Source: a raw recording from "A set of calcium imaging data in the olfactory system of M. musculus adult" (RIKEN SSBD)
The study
In vivo two-photon GCaMP imaging of the adult mouse olfactory system (sensory neurons, their axon terminals in glomeruli, and mitral/tufted cells), comparing activity during nasal airflow and during odors at several dilutions.

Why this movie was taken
It is one trial of an odor series, not chosen for what it shows. A living, tracheotomized mouse is sniffed artificially, one cycle per 0.6 s (inferred). GCaMP3 reports calcium in mitral/tufted cells, probably dendrites in glomeruli (inferred). Odor: ethyl hexanoate 1:100 (inferred from the file label), for 12 s. Stimulus times were not recorded; onset near 55 s, hence offset near 67 s, is inferred from other trials. Both panels show the same 390 x 24 µm strip, 0.66 µm per movie pixel. Top: fluorescence, lightly smoothed. Bottom: dF/F against the 48-53 s mean, blurred by 4 µm: black no change, red +30%, yellow +80%, white +150% or more, blue -25%, cyan -50%. 284 frames, 0.098 s apart, each the mean of 3 scans, cover 48.0-75.9 s of an 81 s recording. No motion or bleaching correction; detector offset not subtracted.

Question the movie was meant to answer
Does calcium in this strip change around the odor period, and if so where, when and in which direction?

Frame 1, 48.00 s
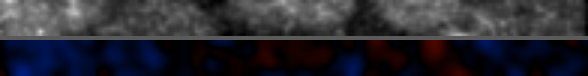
The strip probably crosses several olfactory bulb glomeruli, where the apical dendritic tufts of mitral and tufted cells receive input from sensory axons. All axons entering one glomerulus normally carry the same odorant receptor, so each glomerulus acts as one input channel. Sensory axons release glutamate onto the tufts, while periglomerular and short-axon cells restrain them, so an odor can raise calcium in some glomeruli and lower it in others. GCaMP3 follows the calcium that enters with depolarization and spiking, but too slowly to resolve single spikes. Airflow alone can also drive the system, because many sensory neurons respond to mechanical stimulation, and here each artificial sniff comes every 0.6 s, about six frames. Ethyl hexanoate, a fruity ester, will test which channels respond on top of that rhythm.

For now the dendrites are at rest, about 7 s before the inferred odor onset. Resting GCaMP3 fluorescence fills patches tens of micrometres wide, a plausible size for glomeruli, and the dim gaps between them are probably glomerular borders or vessels. Calcium signal sits modestly below baseline in the patches at one end and slightly above it in the middle ones. These differences could reflect sniff phase, spontaneous activity, noise or slight tissue movement; one frame cannot separate them.

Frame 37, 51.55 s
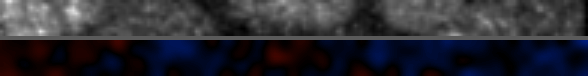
The dendrites are at rest with respect to odor, yet most patches already follow the artificial sniff. Calcium in the brightest end patch rises and falls by roughly 5% about every 0.6 s, peaking near 48.8, 49.3, 50.0, 50.7 and 51.2 s. The dimmer patch beside it and the middle patch pulse more weakly and nearly in step, while the far tissue pulses in the opposite half of the cycle. Airflow alone probably drives this rhythm, since sensory neurons respond to air pressure (PMC8007577); the opposite phases could reflect different latencies, inhibition or a different mix of cells, as mitral and tufted cells lock differently to the sniff (PMC7378796). The patch beyond the second dark gap shows no such rhythm, so neither movement nor a shared brightness change explains it.

The dimmer patch also has one larger event: its sniff peak grows to about 8% at 49.9 s and 14% at 50.5 s, then falls slightly below baseline by 51.4 s. A brief spontaneous burst shared by the tufts of one glomerulus, or a stronger airflow response, could cause it. An odor response should exceed these pulses.

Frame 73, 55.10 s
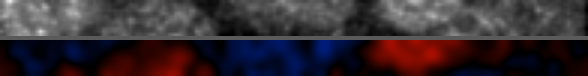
Two glomerulus-sized patches of mitral/tufted dendrites now gain calcium together, while the middle patch between them does not. Until about 55.0 s the weak airflow rhythm continues in the end, middle and far patches. Then, within one sniff cycle, the patch beyond the second dark gap climbs to roughly 15-20% above baseline, and the dimmer patch beside the brightest end patch rises about half as much. The first was already faintly raised, by about 5%, from 54.3 s. The timing fits the first odor-laden sniff: receptor axons that bind the ester would release glutamate, depolarizing the tufts and opening calcium channels. The patch beyond the second gap had no airflow rhythm, so its rise is the better evidence; the dimmer patch is still within the size of its earlier burst.

The middle patch sits about 5% below baseline and has been slightly low since 53 s, before the rise, so this is probably not odor-evoked inhibition. The brightest end patch is just leaving the trough of its sniff cycle and shows no response yet.

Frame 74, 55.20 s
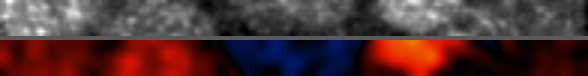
The mitral/tufted dendrites are now responding beyond their airflow pulses, and the response differs by glomerulus. In about 0.1 s, the patch beyond the second dark gap roughly doubles its gain, from 17% to 37% above baseline and nearer 45-50% in its core, while the dimmer patch near the brightest end reaches about 17%, with more in its core. So steep a rise, despite GCaMP3's slow kinetics, suggests many tufts firing nearly together, probably driven by a synchronous volley of receptor-axon glutamate and reinforced by dendritic coupling. This strengthens the first-odor-sniff reading, because the strongest patch followed none of the earlier odorless sniffs.

The brightest end patch also swings from near baseline to about 12%, barely above its largest airflow pulse so far, so it may be starting a weaker or later response. The middle patch stays about 5% low without deepening, so it shows no new inhibition. Its independence argues against a tissue-wide brightness change and fits separate receptor channels.

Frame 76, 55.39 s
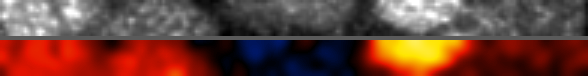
Three glomerulus-sized patches of mitral/tufted dendrites are now active, each with its own strength and timing. The patch beyond the second dark gap still leads, climbing to about 75% above baseline on average and 90% in its core as the gain fills it nearly to its borders. This filling fits tufts of many sister cells sharing the same receptor-axon input.

The brightest end patch, equivocal before, jumps to about 25% by 55.30 s and then barely rises. That is about three times its airflow pulses, so it has joined the response, roughly 0.1 s after the others. Weaker receptor drive could cause such a lag by taking longer to bring its cells to threshold. The dimmer patch beside it has already levelled off near 25%, perhaps because the first sniff's glutamate volley is waning or periglomerular inhibition is limiting it.

The middle patch stays within 5% of baseline, giving no sign of odor-evoked inhibition. The far tissue gains only about 10%, little more than the airflow pulse it gave one sniff earlier and at the expected moment, so the odor need not have excited it.

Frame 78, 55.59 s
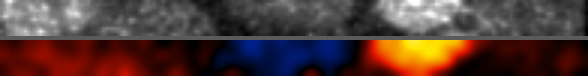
The mitral/tufted dendrites now show how differently the glomeruli carry calcium across one sniff. The patch beyond the second dark gap eases only from nearly 80% to about 67% above baseline at the end of its first steep climb. Strong receptor input, continued firing and slow GCaMP3 decay could all hold it up until the next sniff.

The brightest end patch falls within 0.2 s from 27% to about 14%, and its dimmer neighbour from 22% to 8%. This is the trough expected between sniffs: both patches dipped on the same 0.6 s cycle before odor, so their weaker drive has probably lapsed, with calcium being pumped out, perhaps aided by periglomerular inhibition. It does not yet show that either response has ended. The far tissue falls from 10% to 5% as its own sniff pulse passes.

The middle patch is about 6% below baseline, no lower than before the odor, so it gives no clear sign of inhibition.

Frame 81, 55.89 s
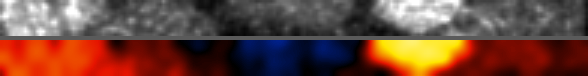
The mitral/tufted dendrites of the brightest end patch fire again, harder than before, probably because a second odor-laden sniff has reached their receptor axons. Their calcium stays near 14% above baseline until 55.69 s, then climbs to about 28% and 38% in the next two frames, rising across the whole patch. This rise begins roughly 0.5-0.6 s after the first, close to one sniff cycle. Calcium left from the first sniff, or stronger axon input, could make this peak larger.

The patch beyond the second dark gap resumes its climb from about 70% to nearly 90%, as expected if successive sniffs add before GCaMP3 decays. The dimmer patch starts up later from its trough, reaching 13%, mostly at its edge with the end patch. The far tissue rises again to about 12%, slightly more than on the previous sniff.

The middle patch stays about 5% low without deepening, so the end patch's rise is not a shared change of brightness or focus.

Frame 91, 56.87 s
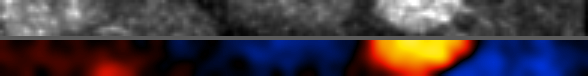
The mitral/tufted dendrites now show a third kind of response: the far tissue turns from a small rise to suppression. Its calcium peaks near 18% above baseline at 56.0 s, about twice its airflow pulses, then crosses baseline by about 56.3 s and falls to about 13% below, and its sniff pulses fade as it sinks. Strongly driven glomeruli could recruit periglomerular and short-axon cells that inhibit this neighbour. Loss of its own excitatory drive is at least as likely: where glutamate and calcium were imaged together, suppressed tufts nearly always received less glutamate (PMC8059884). The lag of about a second fits a process that builds over sniffs.

The end patch gives peaks of about 41% at 56.0 s and 33% at 56.6 s, one sniff apart, then sinks to a few percent. It therefore follows sniffs without accumulating calcium and is already weakening, perhaps through adaptation or inhibition. A spot at its border with the dimmer patch stays higher, possibly a separate dendrite.

The strongest patch also pulses, near 99%, 75%, 92% and then about 70%, its drive outlasting each sniff. The middle patch remains about 5% low, with no clear odor effect.

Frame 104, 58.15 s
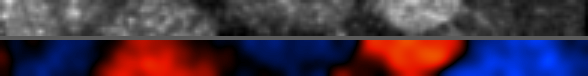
The odor response is changing balance between glomeruli: the dimmer patch's mitral/tufted dendrites keep firing on every sniff while the early responders weaken. Its calcium peaks near 24% at 57.17 s and 23% at 57.76 s, with troughs of 5-8% between, and is climbing through 21% at 58.15 s. The peaks are one sniff apart and match the size of its first response at 55.3 s, so this patch is following the odor-laden sniffs steadily rather than being recruited late. The border spot leads at about 35%, then merges into these pulses, so it probably belongs to this glomerulus.

The strongest patch steps down with the sniffs, from about 72% to peaks near 63%, and stands in a trough of 36% at 58.15 s. The end patch's pulses shrink to 12% and 7%, the size of its airflow pulses, with troughs slightly below baseline. Receptor adaptation or growing inhibition could explain both declines. The far tissue flattens at nearly 20% below baseline with hardly any sniff pulse left, so it has lost its airflow response as well as its resting calcium.

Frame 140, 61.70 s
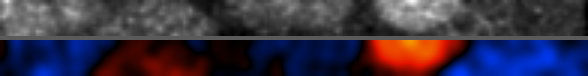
The mitral/tufted dendrites have settled into a sustained odor response, in which two glomeruli stay excited sniff by sniff and the far tissue stays suppressed. The dimmer patch peaks at 35% at 58.35 s and then at about 24-31% on nearly every sniff to 61.3 s, with troughs near 8-15%. Its activity is therefore maintained with little adaptation, fed by repeated volleys of axonal glutamate.

The strongest patch is less steady. It peaks near 62% at 58.45 s, weakens to peaks of 42% and 34% and a trough of about 20% over the next two sniffs, then returns to about 55-62% from 60.2 s. Drive that varies from sniff to sniff, or fluctuating inhibition, fits this better than adaptation alone.

The far tissue remains 15-20% low and nearly flat, now for about 5 s, which favours a sustained loss of drive or sustained inhibition; recovery after odor offset would test this. The end patch has returned to small airflow-sized pulses around a mean about 5% below baseline, and the middle patch stays a few percent low with weak pulses, so neither shows clear inhibition.

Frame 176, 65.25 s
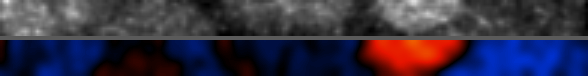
The glomerular pattern is essentially held: the odor still excites two channels while the far tissue stays suppressed. The strongest patch's mitral/tufted dendrites remain well above baseline about 10 s after the inferred onset, so its receptor axons probably still drive it, although more weakly than at its early peak. Its sniff peaks reach about 70% at 62.6 s, fall away to a low of 25% around 63.4 s, and recover to 58-63% by 64.4-65.0 s. A slump and recovery spread over several sniffs supports variable drive rather than steady adaptation.

The dimmer patch still pulses with nearly every sniff, peaking near 16-22% and falling to a few percent or baseline in between, so its response is smaller than at 58-60 s but not spent.

The far tissue stays about 15% low, now for nearly 9 s, even when the strongest patch slumps, so its suppression does not track that neighbour's output from sniff to sniff. The end patch pulses weakly around baseline and the middle patch's airflow pulses are returning, to about 5%.

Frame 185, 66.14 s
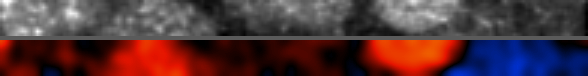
The mitral/tufted dendrites of the dimmer patch keep following the sniff rhythm: calcium climbs from near baseline to about 16% at 65.55 s, falls to 2% by 65.84 s, then reaches 24%, and over 30% in its core, at 66.14 s. The peaks lie 0.59 s apart, one sniff cycle, as expected if each inhalation brings a fresh volley of axonal glutamate.

The end and middle patches pulse in step, by about 6-14%, close to the size of their pulses before the odor, so this part is probably airflow-driven input rather than an odor response. The far tissue is still about 12% low at the second peak. The dimmer patch's swings are two to three times larger than its own resting pulses, which points to added odor drive. Both peaks precede the inferred offset, so they are unlikely to be an off-response.

The strongest patch rides higher but also fluctuates, between about 47% and 30%, and begins to rise again at 66.14 s, slightly after the dimmer patch. Calcium left from earlier sniffs would keep its troughs well above baseline.

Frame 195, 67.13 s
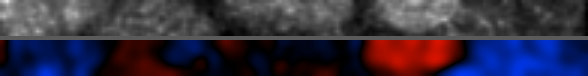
The glomeruli complete another sniff cycle, and the strongest patch's mitral/tufted dendrites then lose about half their calcium signal near the inferred odor offset. The dimmer patch falls from 24% to about 5% at 66.44 s, recovers to 23% by 66.73 s, then drops close to baseline by 67.13 s. This supports repeated volleys of axonal input.

The strongest patch follows the same rhythm, dipping from 49% to about 36% and returning to about 50%. Its final fall, from 48% to 23% in 0.3 s, goes below the preceding trough, as weakening receptor drive would produce. It also dipped this low mid-odor, however, so the next sniffs must show whether input has ended.

The end patch gives one more airflow-sized pulse, to about 12%, and swings down to about 8% below baseline, an ordinary trough. The middle patch pulses to about 7%. The far tissue eases to about 8-10% low at its highest and returns to about 16% low, so it shows no lasting recovery yet.

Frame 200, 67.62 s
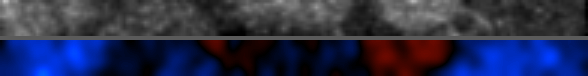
The strongest patch's mitral/tufted dendrites are probably losing their odor drive: their calcium misses the sniff-timed rebound and keeps sinking. The last peaks predict another at about 67.2-67.4 s, but this patch only holds near 22% at 67.22 s, then slides to about 10% by 67.62 s, below its mid-odor dips. The gradual slope fits remaining calcium being cleared and GCaMP3 releasing it slowly, near the inferred offset.

The end patch also misses its pulse, and more surprisingly so: it followed airflow before and during the odor, yet now slides without a rebound to about 18% below baseline. An offset suppression is therefore beginning in a glomerulus the odor had excited only briefly. Inhibition or reduced glutamate release from its axons could cause it; bleaching would not switch on within a sniff.

The middle patch still pulses, to about 9% at 67.32 s, and the dimmer patch gives a small pulse of about 6%, so the sniff continues and no shared brightness loss explains the other falls. The far tissue stays about 17% low, so its suppression has not lifted.

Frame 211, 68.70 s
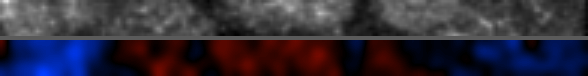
The odor's grip on the circuit is loosening: mitral/tufted dendrites that stayed quiet or suppressed during the odor now gain calcium, while the strongest patch keeps losing it. The middle patch's sniff pulses grow to about 15% at 67.9 s and 18% at 68.4 s, with troughs near 5%, compared with 5-9% late in the odor. An off-response, or airflow-driven input released from inhibition, could explain this; its slight deficit early in the odor may therefore have included weak inhibition, despite its pre-odor onset.

The far tissue begins to recover, from about 17% to 7% below baseline, as expected when whatever suppressed it is withdrawn. The fine bright process at its border with the strongest patch brightens with it, which probably reports returning calcium there.

The strongest patch falls from 10% to baseline, supporting lost receptor drive. The dimmer patch gives only a pulse of about 8%, and the end patch remains 12-18% low with hardly any sniff pulse, so release is uneven and the end patch is still being held down.

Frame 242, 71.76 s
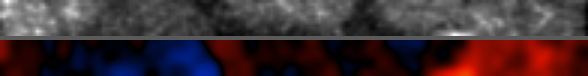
The far tissue's mitral/tufted dendrites pass from suppression into excitation, and their sniff rhythm returns with it. Mean calcium reaches baseline at about 69.7 s, then climbs in sniff-sized steps, with peaks near 6% at 70.0 s, 11% at 70.7 s and 14% at 71.3 s, and 16% by 71.76 s. A bright process or small cell at the border with the strongest patch leads the rise and reaches about 30%. Restored airflow input, release from inhibition, or an off-response could drive this. The slow ramp under the pulses takes seconds, which a single rebound burst would not.

The middle patch keeps pulsing with each sniff, peaking near 13-15%, well above its 3-7% before the odor, so its airflow response is enhanced and continues as the far tissue's grows. The strongest patch stays mostly near baseline, with one rise to 10%, so its odor response is over. The dimmer patch wanders to about 6% below baseline. The end patch recovers gradually from about 16% below, its sniff pulses regrowing to a peak of 8% above at 71.6 s.

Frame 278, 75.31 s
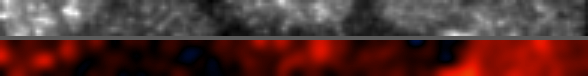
The far tissue's mitral/tufted dendrites hold the excitation that replaced their suppression, some 8 s after the inferred odor offset, and they express it as a sniff rhythm. Calcium swings between about 8-14% and 17-22% above baseline on every cycle, again roughly opposite to the end and middle patches, as before the odor. So the airflow response has returned on top of a raised mean. That persistence makes brief rebound depolarization a weak sole explanation; continued airflow drive with lasting disinhibition is a better guess, though slow focus drift could add to the raised mean.

The end patch has regained its airflow pulses and they grow, from about 5-13% to 19% at 75.1 s, with small spots near 30%. Its post-odor dip was therefore reversible, which excludes bleaching and favours suppression. The middle patch also pulses on every sniff, peaking between about 11% and 19%. The strongest patch stays within about 15% of baseline, so its odor response does not return, and the dimmer patch wanders around baseline.

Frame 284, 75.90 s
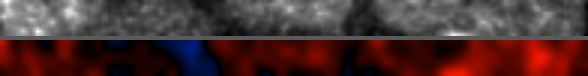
After the odor, the middle patch's mitral/tufted dendrites still pulse, probably with airflow. Their calcium dips to about 7% above baseline at 75.41 s, climbs to 18% by 75.70 s, with spots near 25-30%, and returns to 8% by 75.90 s, all within one sniff. The end patch goes from 3% to 15% almost in step, so they may share the timing of this input.

The far tissue moves the other way, easing from 20% to about 12% at 75.6-75.7 s and then recovering to 17%. Opposed phases like these were present before the odor, so they belong to the resting circuit rather than to the odor's aftermath. Different sniff latencies, inhibition or a different balance of mitral and tufted cells could produce them; a slow sideways drift of about a micrometre changes the edges of the dark gaps but is far too gradual to make the pulses.

The strongest patch reaches only about 14% without resuming its odor response. Overall, the odor strongly excited this channel and suppressed the far tissue, whose later excitation has not fully faded as the movie ends.

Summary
Mitral/tufted dendrites receive glutamate from sensory axons in glomeruli, each normally serving one odorant receptor, while local interneurons link glomeruli through inhibition. Before odor, most patches already pulsed by 3-5% with each 0.6 s sniff, probably driven by airflow; the far tissue pulsed in the opposite phase and the patch beyond the second dark gap did not pulse. From 55.1 s, near the inferred onset, that patch rose to about 75% above baseline by 55.39 s and nearly 100% by 56.0 s, then varied between roughly 20% and 70% until about 67 s. The dimmer patch pulsed by about 16-35% on nearly every sniff throughout. The end patch responded for three or four sniffs (27%, 41%, 33%, 12%) and returned to airflow-sized pulses. The far tissue fell below baseline from about 56.3 s, to 15-20% low, and nearly lost its sniff rhythm. After about 67 s the strongest patch lost its response, the end patch fell about 18% below baseline for several seconds, the middle patch's sniff pulses grew to 14-18%, and the far tissue recovered by 69.7 s and rose to about 20% with its rhythm restored.

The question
Yes: calcium changes around the odor period, in both directions. The strongest patch answers this clearly, rising at 55.10-55.39 s and nearly back by 67.62 s. The dimmer patch is excited sniff by sniff throughout, the end patch only to about 57 s. The far tissue decreases (56.4-69.7 s), then rises above baseline to the end. At offset the end patch decreases (67-71 s) and the middle patch increases. Three other trials of this odor show the same pattern: the far tissue crosses below baseline at about 56.2 s and back above it at 68.6-69.4 s.

The cause is only partly answered. Odor times are inferred and there is no airflow-only trial. Sideways drift was only about 1 µm and slow, and sniff-locked sideways movement was under 0.1 µm, so movement in the plane does not explain the main changes; depth was not measured. The decreases are suppression, but whether by lateral inhibition or by loss of glutamate input is unknown: in simultaneous glutamate and calcium imaging, suppressed tufts nearly always received less glutamate (PMC8059884).

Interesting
1. The far tissue loses its airflow rhythm along with its resting calcium, then regains both and overshoots. I am confident of the signal change, because it recurs in all four trials and the bright process at its border dims and recovers on the same schedule, but not of the cause. Imaging glutamate release beside calcium, then local GABA-receptor block, would separate lost drive from inhibition.

2. The end patch, briefly excited by the odor, is suppressed at offset and almost stops following airflow for about two seconds. This also recurs in the other trials, so confidence is high for the event and low for the mechanism. Varying odor duration would show whether it depends on offset.

3. The strongest patch slumps and recovers during odor (59.2-60.2 s, 63.4-64.4 s), at times that differ between trials. Fluctuating axonal drive or inhibition could cause this; recording airflow and imaging axon terminals alongside dendrites would separate these.

